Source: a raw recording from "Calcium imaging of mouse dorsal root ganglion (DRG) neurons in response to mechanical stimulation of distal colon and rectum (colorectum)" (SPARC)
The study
The authors keep mouse colorectum, spinal nerves and T12 to S1 DRGs connected ex vivo in warm Krebs solution, stimulate the colorectum mechanically and chemically, and image DRG neurons to characterise colorectal afferents and map where they lie.

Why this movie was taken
It is one of many routine recordings, made across ganglia, animals and stimuli; it was not chosen for what it shows. It films the T13 DRG of a male mouse (20200101, 13.5 weeks, saline group). VGLUT2 sensory neurons express GCaMP6f (brighter when calcium rises); widefield. Only a small share of a ganglion's neurons serve the colon. The stimulus, read from the file name, is probably graded distension (steps from 15 to 60 mmHg); onset times are not recorded. Top: fluorescence as deposited, reduced. Bottom: same field, aligned, each spot's rise over baseline relative to its surroundings (black none, white 4%), lightly smoothed. It hides field-wide changes; movement, focus shifts or debris can light it up, and rings or crescents are probably dust. 180 frames, 0 to 29.8 s, one kept in 10, so brief events can be missed. Scale not recorded.

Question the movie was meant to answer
Do any neurons in this ganglion change calcium during the recording, and if so where and when?

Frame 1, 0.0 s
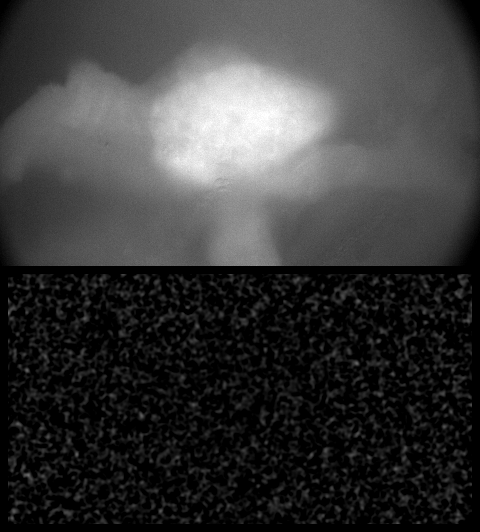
The T13 ganglion houses the cell bodies of sensory neurons whose single axons split, one branch running out to skin, muscle or viscera and the other into the spinal cord. The packed VGLUT2-lineage somata make the ganglion the brightest tissue here through resting GCaMP6f fluorescence, while the paler tissue on either side and the stalk leaving it are probably nerve and root, where thin axons hold less indicator.

Distending the colorectum should open mechanically gated channels in stretch-sensitive endings. Spikes then travel to the ganglion, and as they invade the soma, voltage-gated calcium channels let calcium in. GCaMP6f typically brightens within a fraction of a second and fades over about a second or less after a brief burst; in a similar mouse preparation it resolved single spikes in DRG somata at up to 4 Hz (PMC6513768). A responding afferent should therefore appear as a soma-sized spot that lasts as long as its firing. Colonic afferents are few in any ganglion, so one or two responders, or none, would be plausible.

At the start no neuron stands out as active. The rise map holds only faint, fine speckle, slightly weaker over the ganglion than over the bath, which fits camera noise. The bright ganglion therefore reports indicator content and cell density, not firing; a shared, ganglion-wide calcium level would be hidden in this map.

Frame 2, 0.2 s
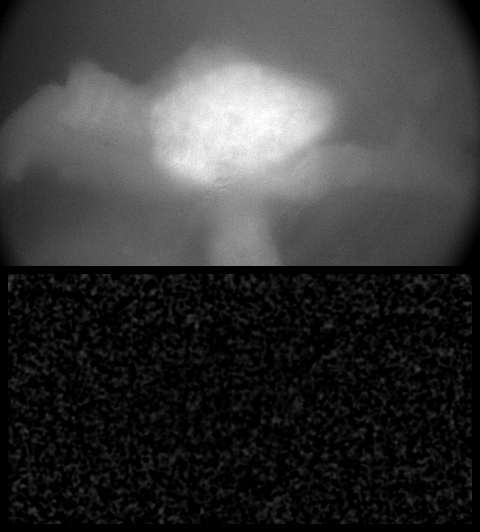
No sensory neuron in the ganglion shows a calcium rise over these 0.2 s. A soma invaded by a burst of spikes should brighten as a compact, cell-sized patch and, because GCaMP6f releases calcium more slowly than it binds it, still be visible in following frames. Instead the rise map holds only weak, reshuffled speckle, slightly fainter than before, with no soma standing out. The speckle is still a little weaker over the ganglion than over the surrounding bath, as expected of photon noise, which is proportionally smaller where resting indicator is bright.

The quiet probably means that the colorectum has not yet been distended, or that no T13 colonic afferent in view has reached threshold. The frames cannot separate these, and single spikes could be too small to detect in widefield.

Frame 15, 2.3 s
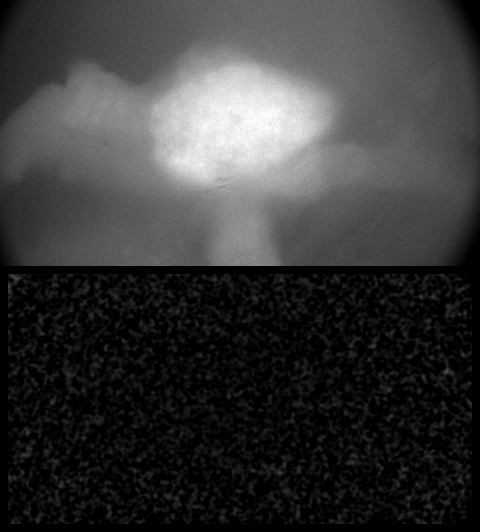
One sensory neuron near the tapering end of the ganglion, just inside its margin by the adjoining nerve, is probably firing in short bursts. A soma-sized patch there rises at 0.3 to 0.5 s, sinks, rises again to about 0.7% at 1.3 to 1.7 s, when it is the strongest spot in the ganglion, and is fading by 2.3 s. Two rises in one place are unlike random noise and suit a few spikes each time, each admitting little calcium, with out-of-focus light from neighbouring somata diluting the signal.

The whole ganglion then shifts by a small fraction of a soma's width at about 1.8 to 2.0 s. That could be a tug passed along the nerves as the colorectum is first filled, although nothing in the field shows the gut. Both rises came before the shift, so they are neither caused by that movement nor evoked by it; ongoing firing is the simpler reading.

The faint spot at 2.3 s lies well outside the ganglion, where no somata are expected, and is probably noise or debris. No recruitment of several afferents is visible.

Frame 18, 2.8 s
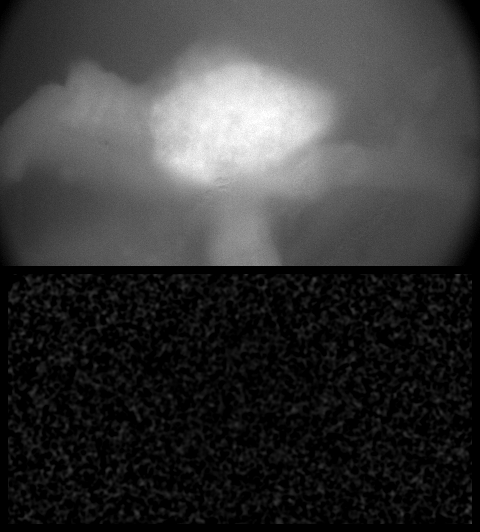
The neuron near the tapering end falls quiet over this half second, its small calcium rise sinking into the speckle by 2.8 s, and no other soma rises. Sustained spiking would reload the soma with calcium faster than pumps clear it and keep GCaMP6f bright, so if it fired earlier, it did so only in brief, small bursts.

The ganglion still sits in the slightly shifted position it took at about 2 s. If that shift marks the start of a distension step, a low first pressure has recruited no T13 afferent that this map can show within about a second.

The remaining speckle changes from frame to frame and is no stronger over the ganglion than over nerve or bath, again pointing to camera noise. Stretch-sensitive colonic afferents, if present in view, are therefore probably below threshold or firing too sparsely to see.

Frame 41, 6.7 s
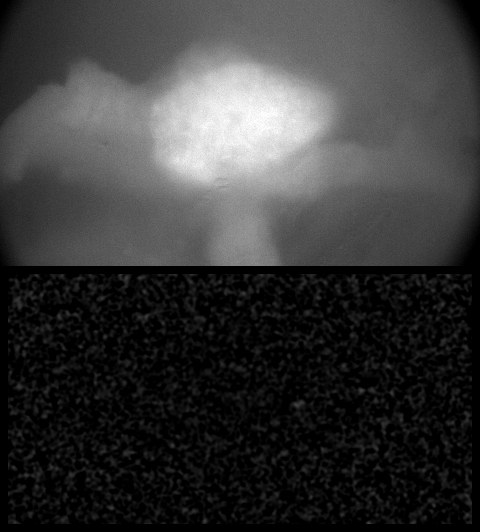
The neuron near the ganglion's tapering end is firing again and for longer. Its site is low at 2.8 to 3.7 s and shows a slight, brief rise at 4.0 to 4.2 s. From 4.8 s it stays up, reaching nearly 0.9% at 6.0 s and still about 0.7% at 6.7 s. A single brief burst would mostly have faded in that time, so repeated spikes are probably reloading the soma with calcium as pumps clear it. The small size is plausible for sparse firing diluted by out-of-focus light from neighbouring somata.

The ganglion holds its shifted position through this rise, and other parts of its margin stay dark, so movement is a poor explanation. If the shift at about 2 s was the start of a distension step, this neuron began its longer bout almost three seconds later and had already fired before it. That loose timing suits ongoing discharge better than a stretch response, though a slow rise of wall tension could still be driving it. No other soma joins in, so recruitment in view is minimal.

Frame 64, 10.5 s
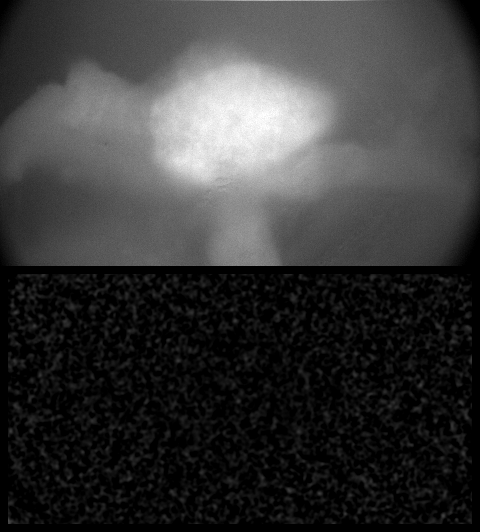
The neuron near the ganglion's tapering end keeps firing for another two seconds, then stops or falls below detection. Its soma-sized rise dips at 7.0 to 7.2 s, recovers by 8.0 s and peaks near 0.95% at 8.7 s. It drops to about 0.4% by 9.2 s, leaving only a trace that merges with the speckle by about 9.8 s. Counting from 4.8 s, the episode lasted about four seconds, far longer than GCaMP6f holds the signal of one brief burst, so repeated spikes probably kept refilling the soma with calcium. The fall fits pumps and buffers clearing a small load once spiking ends.

The ganglion springs back at about 6.9 s, after five seconds in its shifted position, and shifts again at about 8.5 s. Five-second pressure steps were used in a related mouse preparation (PMC6513768), so these movements probably mark the first distension step ending and the second beginning.

The neuron fires through the gap between them and falls silent soon after the second shift, the reverse of what rising pressure should do to a stretch-sensitive ending. Spontaneous discharge therefore fits better, and no second soma joins in.

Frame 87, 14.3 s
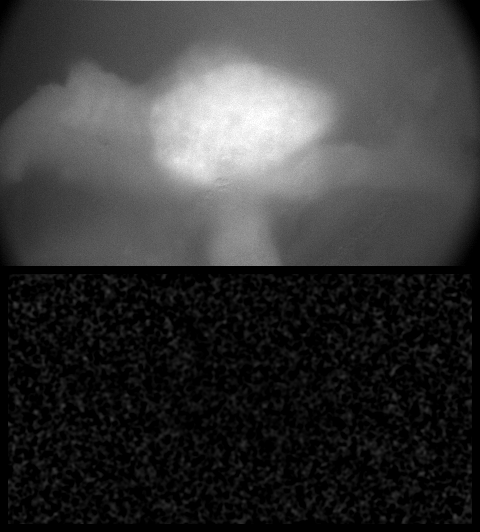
No sensory neuron in the ganglion shows a clear calcium rise over these 3.8 s, and the neuron near the tapering end stays silent. Its site is at most a faint trace at 11.0 to 11.2 s and is at rest afterwards, so its soma has probably pumped its calcium back to rest. The one slightly brighter speck, at 11.8 s, lies far from the ganglion near the edge of the neighbouring tissue, where no somata are expected, and soon fades, so it is probably noise.

The ganglion stays in its second shifted position until about 13.3 s and then springs back, again after about five seconds. If these shifts follow pressure in the colorectum, a complete second step, larger in displacement than the first and probably to a higher pressure, has now come and gone. A slowly adapting stretch afferent held above threshold would be expected to keep its soma loaded throughout.

The silence therefore suggests that no such neuron in view was driven by this step, or only too weakly to see. Sparse single spikes, or bursts falling between the kept frames, could still be missed.

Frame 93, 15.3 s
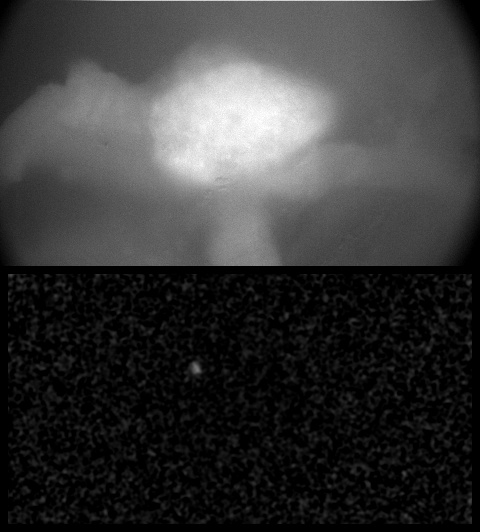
A second neuron, distinct from the earlier one, has begun to fire in the blunt half of the ganglion, opposite the tapering end. Its soma is at rest at 14.7 s, rises at 14.8 s and brightens in each later frame to about 1.5 to 2% at 15.3 s, the strongest response so far.

GCaMP6f would brighten more abruptly and then start to fade after one brief burst. This climb over half a second or so instead suggests a train of spikes, each opening voltage-gated calcium channels in the soma before pumps clear the previous load.

The onset nearly coincides with a third shift of the whole ganglion, at 14.9 to 15.1 s and larger than the first two. If each shift is a pressure step passed along the nerves, this neuron may be a colonic afferent whose threshold was crossed only now. The shift itself is a small fraction of a soma's width and far too little to imitate a rise of this size well inside the ganglion.

No neighbouring soma joins in, and the earlier neuron stays silent. A single coincidence does not prove the link, so spontaneous firing remains possible.

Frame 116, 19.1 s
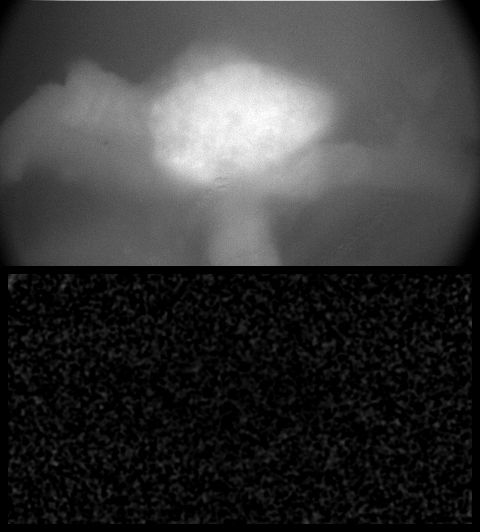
The second neuron keeps firing for about three seconds more, then stops, and its soma has almost cleared the calcium. Its rise holds near 2%, with a slight peak around 16.5 s, and stays strong to about 18.1 s. Such a plateau means each spike's calcium entry roughly balanced removal by pumps and buffers, so the spike train was probably fairly steady. The soma is clearly dimmer at 18.5 s and barely above the speckle at 19.1 s. The fade, with a time constant of roughly half a second, fits the end of spiking followed by calcium clearance and its release from GCaMP6f.

The ganglion stays in its third shifted position throughout, so if that position reports distension, the firing stopped while stretch was still held. Adaptation of the ending is then likelier than a fall in pressure. Splanchnic muscular afferents adapt faster than pelvic ones, and mesenteric afferents often adapt rapidly and have noxious thresholds (PMC6288476), so a thoracolumbar colonic neuron could behave this way. A spontaneous bout that ended by itself is also possible.

The earlier neuron stays silent. If both were stretch afferents on rising steps, the first should probably have fired again, so they do not share one explanation.

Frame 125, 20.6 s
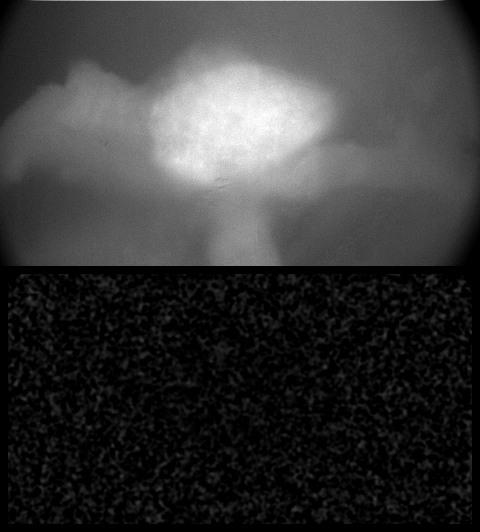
A third neuron has probably begun to fire as the second returns to rest. The second neuron's remnant at 19.1 s shrinks into the speckle over the next second, as pumps and buffers finish clearing the calcium left by its spike train.

Meanwhile a weak patch of about 0.5% appears at 19.5 s and stays at one place to 20.6 s. It lies in the blunt half of the ganglion, nearer the margin on the side away from the stalk. That place is more than three soma widths from the second neuron, so this is not the same cell firing again. It is only just stronger than the speckle, but holding one position for a second is unlike noise; a sustained train should make it grow.

The ganglion springs back from its third shifted position at about 19.7 to 20.2 s. The new patch begins slightly before that and outlasts it, so neither the movement nor a rise in pressure explains its start.

The neuron near the tapering end remains silent, and there is no sign of several afferents being recruited together.

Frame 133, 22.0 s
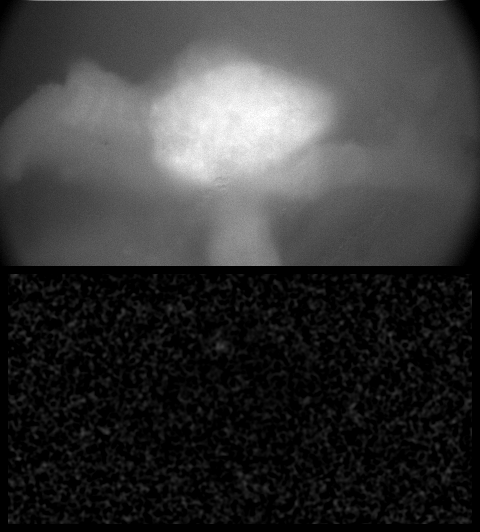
The third neuron, nearer the margin in the blunt half of the ganglion, is now clearly firing. Its soma is faint at 20.8 to 21.1 s, becomes distinct by 21.3 to 21.5 s and reaches about 0.8% by 22.0 s without shifting. This growth and persistence is what a spike train should produce.

The rise is weaker than the 2% the second neuron reached around 16 s. Its slow climb suggests sparse or gradually accelerating spikes, each adding a little calcium before pumps clear the last load; out-of-focus light from neighbours may also dilute it. The second neuron, several soma widths away, stays at rest.

The ganglion shifts for a fourth time at about 21.4 to 21.7 s, further than before. If this is the next distension step, the third neuron was already climbing before it and shows no jump with it, so its firing looks ongoing and not evoked. The second neuron, which began firing with the previous shift, does not respond at once to this one, which weakens the idea that it simply follows pressure, unless its ending is still adapted. No other soma joins in.

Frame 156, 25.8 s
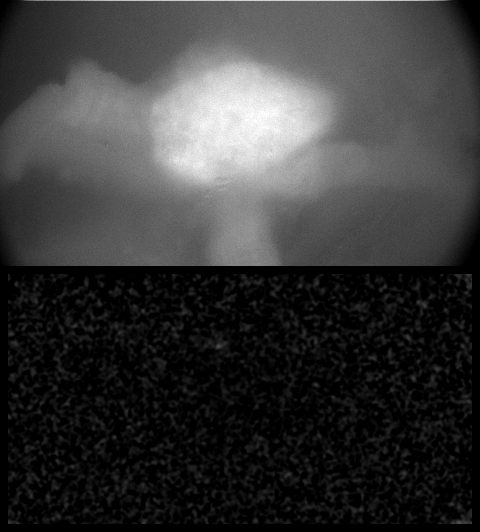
The third neuron keeps firing at a low and fairly steady rate. Its soma stays raised by about 0.7 to 0.9% from 22.0 to 23.8 s, eases to about 0.5% at 24.3 s and is back near 0.8% by 24.8 s, holding about 0.7% at 25.8 s. Even at the low point it is the strongest spot in the ganglion. One burst would have been cleared within this time, so new spikes are probably still admitting calcium, with pumps nearly keeping pace. The shallow dip may be a slowing of firing, but it is hardly larger than the noise.

The ganglion remains in its fourth and furthest shifted position, so if that reports distension, pressure is now at its highest so far. No second soma joins in, and the second neuron and the one near the tapering end both stay silent. A strong step, then, has recruited no visible group of T13 afferents in this focal plane.

Ongoing discharge would suit the third neuron, since its firing started before this step. A slow focus change could leave a lasting weak patch, but it should not favour one soma-sized spot.

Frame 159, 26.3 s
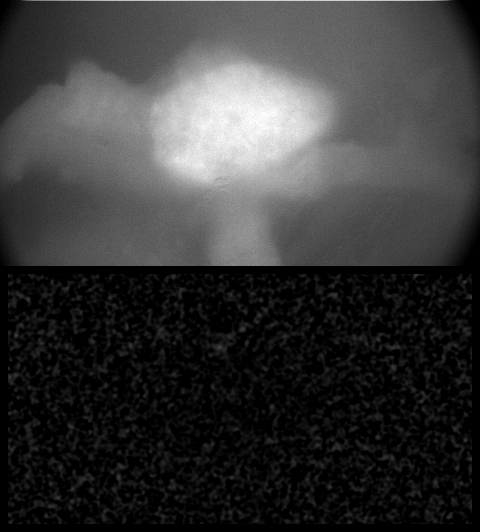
The third neuron, in the blunt half of the ganglion, is probably still firing at a low rate, with no clear change in drive over this half second. Its soma stays raised by about 0.7% at the same place at 26.0 and 26.1 s, and is slightly more diffuse at 26.3 s, a difference within the noise. Without new spikes, pumps and buffers should have removed much of the calcium seen at 25.8 s, so occasional spikes are probably still replacing it.

A small speck appears closer to the margin beside this soma at 26.0 to 26.1 s and is fading by 26.3 s. It could be a brief burst in a neighbouring neuron, but it is smaller than a soma and lies at the steep fluorescence edge, so I do not count it as a response. The second neuron and the one near the tapering end stay silent.

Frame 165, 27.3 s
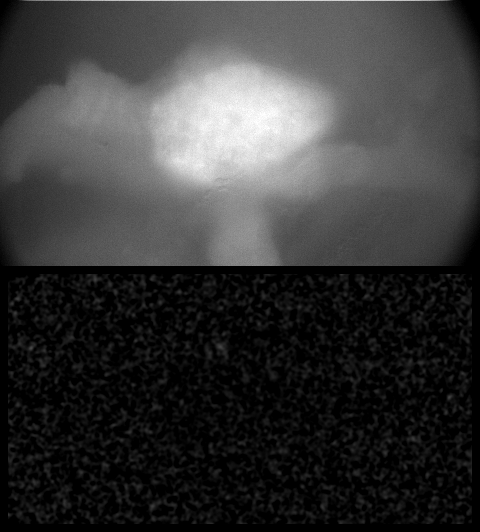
The third neuron keeps firing at a low rate straight through the end of the fourth shift. The ganglion springs back at about 26.3 to 26.6 s, again after five seconds, and the soma's rise does not fall with it: it stays at about 0.7 to 0.85% at the same place from 26.3 to 27.3 s. An unrefreshed calcium load should have faded noticeably within this second, so occasional spikes are still balancing removal by pumps and buffers.

If the shift marks a distension step, its release should quiet a stretch-driven ending. The unchanged signal therefore favours spontaneous discharge, or drive from some other target, over a weakly stretched, slowly adapting colonic ending. It also argues against movement as the source of the patch.

A faint, broader patch near the far edge of the neighbouring tissue at 26.8 to 27.0 s lies where no somata are expected. It appears just as the tissue springs back, so movement or noise is likelier than calcium. No other neuron clearly joins in.

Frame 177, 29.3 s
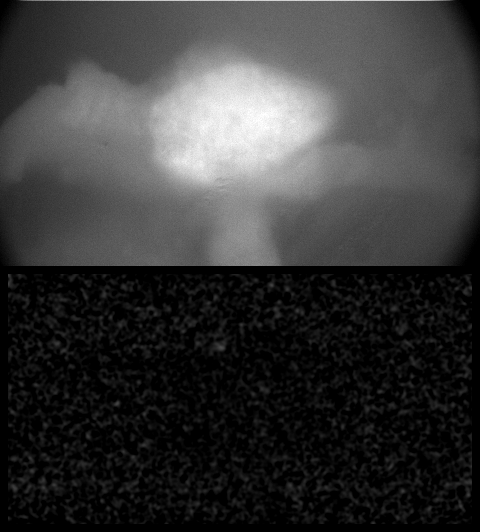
The third neuron continues to fire at a low rate as the recording nears its end. Its soma stays raised by about 0.75 to 0.8% from 27.6 to 28.1 s, eases to just over 0.5% at 28.5 to 29.0 s and is back above 0.8% at 29.3 s. At the low point it is still stronger than any other spot in the ganglion, so it does not fall silent; a few missing spikes would let pumps lower soma calcium this far, but noise could also account for much of the dip.

The ganglion stays close to its unshifted position, so no step of distension appears to be under way, and yet the firing goes on. Sustained signal at one soma without a matching movement suits spontaneous discharge better than a stretch ending near its threshold. No second soma joins in, and the second neuron and the one near the tapering end stay silent.

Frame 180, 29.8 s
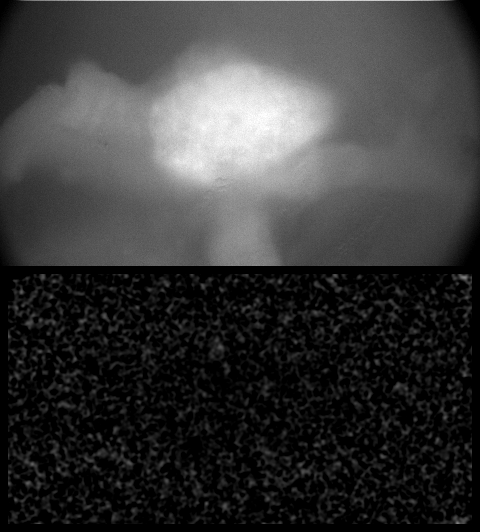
The third neuron is still firing sparsely when the recording ends, without a clear change in rate. Its soma stays raised by about 0.75 to 0.85% from 29.3 to 29.8 s. Speckle strengthens everywhere in the last frame, probably because smoothing has fewer frames to average, so the patch's ring-like outline there cannot be read as biology.

Over the whole movie three separate neurons very probably fired. The strongest rise, near 2%, lasted about four seconds from 14.8 s in the blunt half. The neuron near the tapering end fired earlier, and this third one from about 19.5 s to the end, both at under 1%.

Only the strongest began together with one of the four shifts of the ganglion that probably mark distension steps, and it did not fire on the fourth. Such sparse activity would suit the few colonic afferents expected at T13, but a colonic origin is at best plausible for that one neuron, and the other two look spontaneously active.

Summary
The T13 ganglion holds the somata of sensory neurons. Spikes from a peripheral ending can invade the soma, open calcium channels and brighten GCaMP6f, and pumps then clear the calcium. Most neurons in view showed no detectable change throughout.

Three somata did. One near the tapering end, just inside the margin, rose briefly at 0.3 to 0.5 s and 1.3 to 1.7 s. It rose again, to nearly 1%, from 4.8 to about 9 s. A second, deeper in the blunt half, began near 14.8 s, held about 2% to about 18.1 s and had almost cleared its calcium by 19.1 s, which suggests a train of spikes. A third, nearer the margin on the side away from the stalk and more than three soma widths from the second, appeared at 19.5 s. It held about 0.7 to 0.9% from 22 s to the end with only shallow dips. No group recruitment was seen.

The whole ganglion also shifted four times by a small fraction of a soma's width, at about 2.0 to 6.9, 8.5 to 13.3, 15.0 to 19.8 and 21.5 to 26.4 s. The shifts grew larger. They match the four 5 s steps of 15, 30, 45 and 60 mmHg used in a related mouse preparation (PMC6513768). Changes at similar times appear in two other recordings of this ganglion named for distension, but not in a mucosal shear recording of this focal plane. They probably mark the distension steps.

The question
Yes, three neurons very probably changed calcium, at the places and times above. Displacement this small cannot imitate the rises, although a slow focus change cannot be fully excluded for the third. Only the second neuron started with a step, the third, and it stopped while that shift was still held, as an adapting ending might. Its silence on the larger fourth step weakens the link. The other two ignored the steps, so spontaneous firing fits them better. Pressure was not recorded and nothing identifies a colonic target. Brief events and ganglion-wide changes could be missed.

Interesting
1. The second neuron fired at the start of the third shift only. It could be a high-threshold afferent that adapts; mesenteric afferents of the splanchnic pathway often have noxious thresholds and adapt rapidly (PMC6288476). It could also be a coincidence. Confidence is low. Repeated distension with logged pressure would test it.

2. In the shear recording of the same focal plane, the tapering-end spot rose again by about 0.8% for some six seconds. A recurring rise at one soma supports a real neuron with irregular ongoing discharge. Confidence is moderate for a neuron and lower for spontaneity. Unstimulated recordings, or blocking spikes in the nerve, would test it.

3. The third neuron fired through the end of one step, a whole further step and its release. This suggests that its drive is not colonic stretch. Confidence is moderate that it does not follow the steps and low on why. Retrograde tracing from the colon with single-unit recording would show what it innervates.

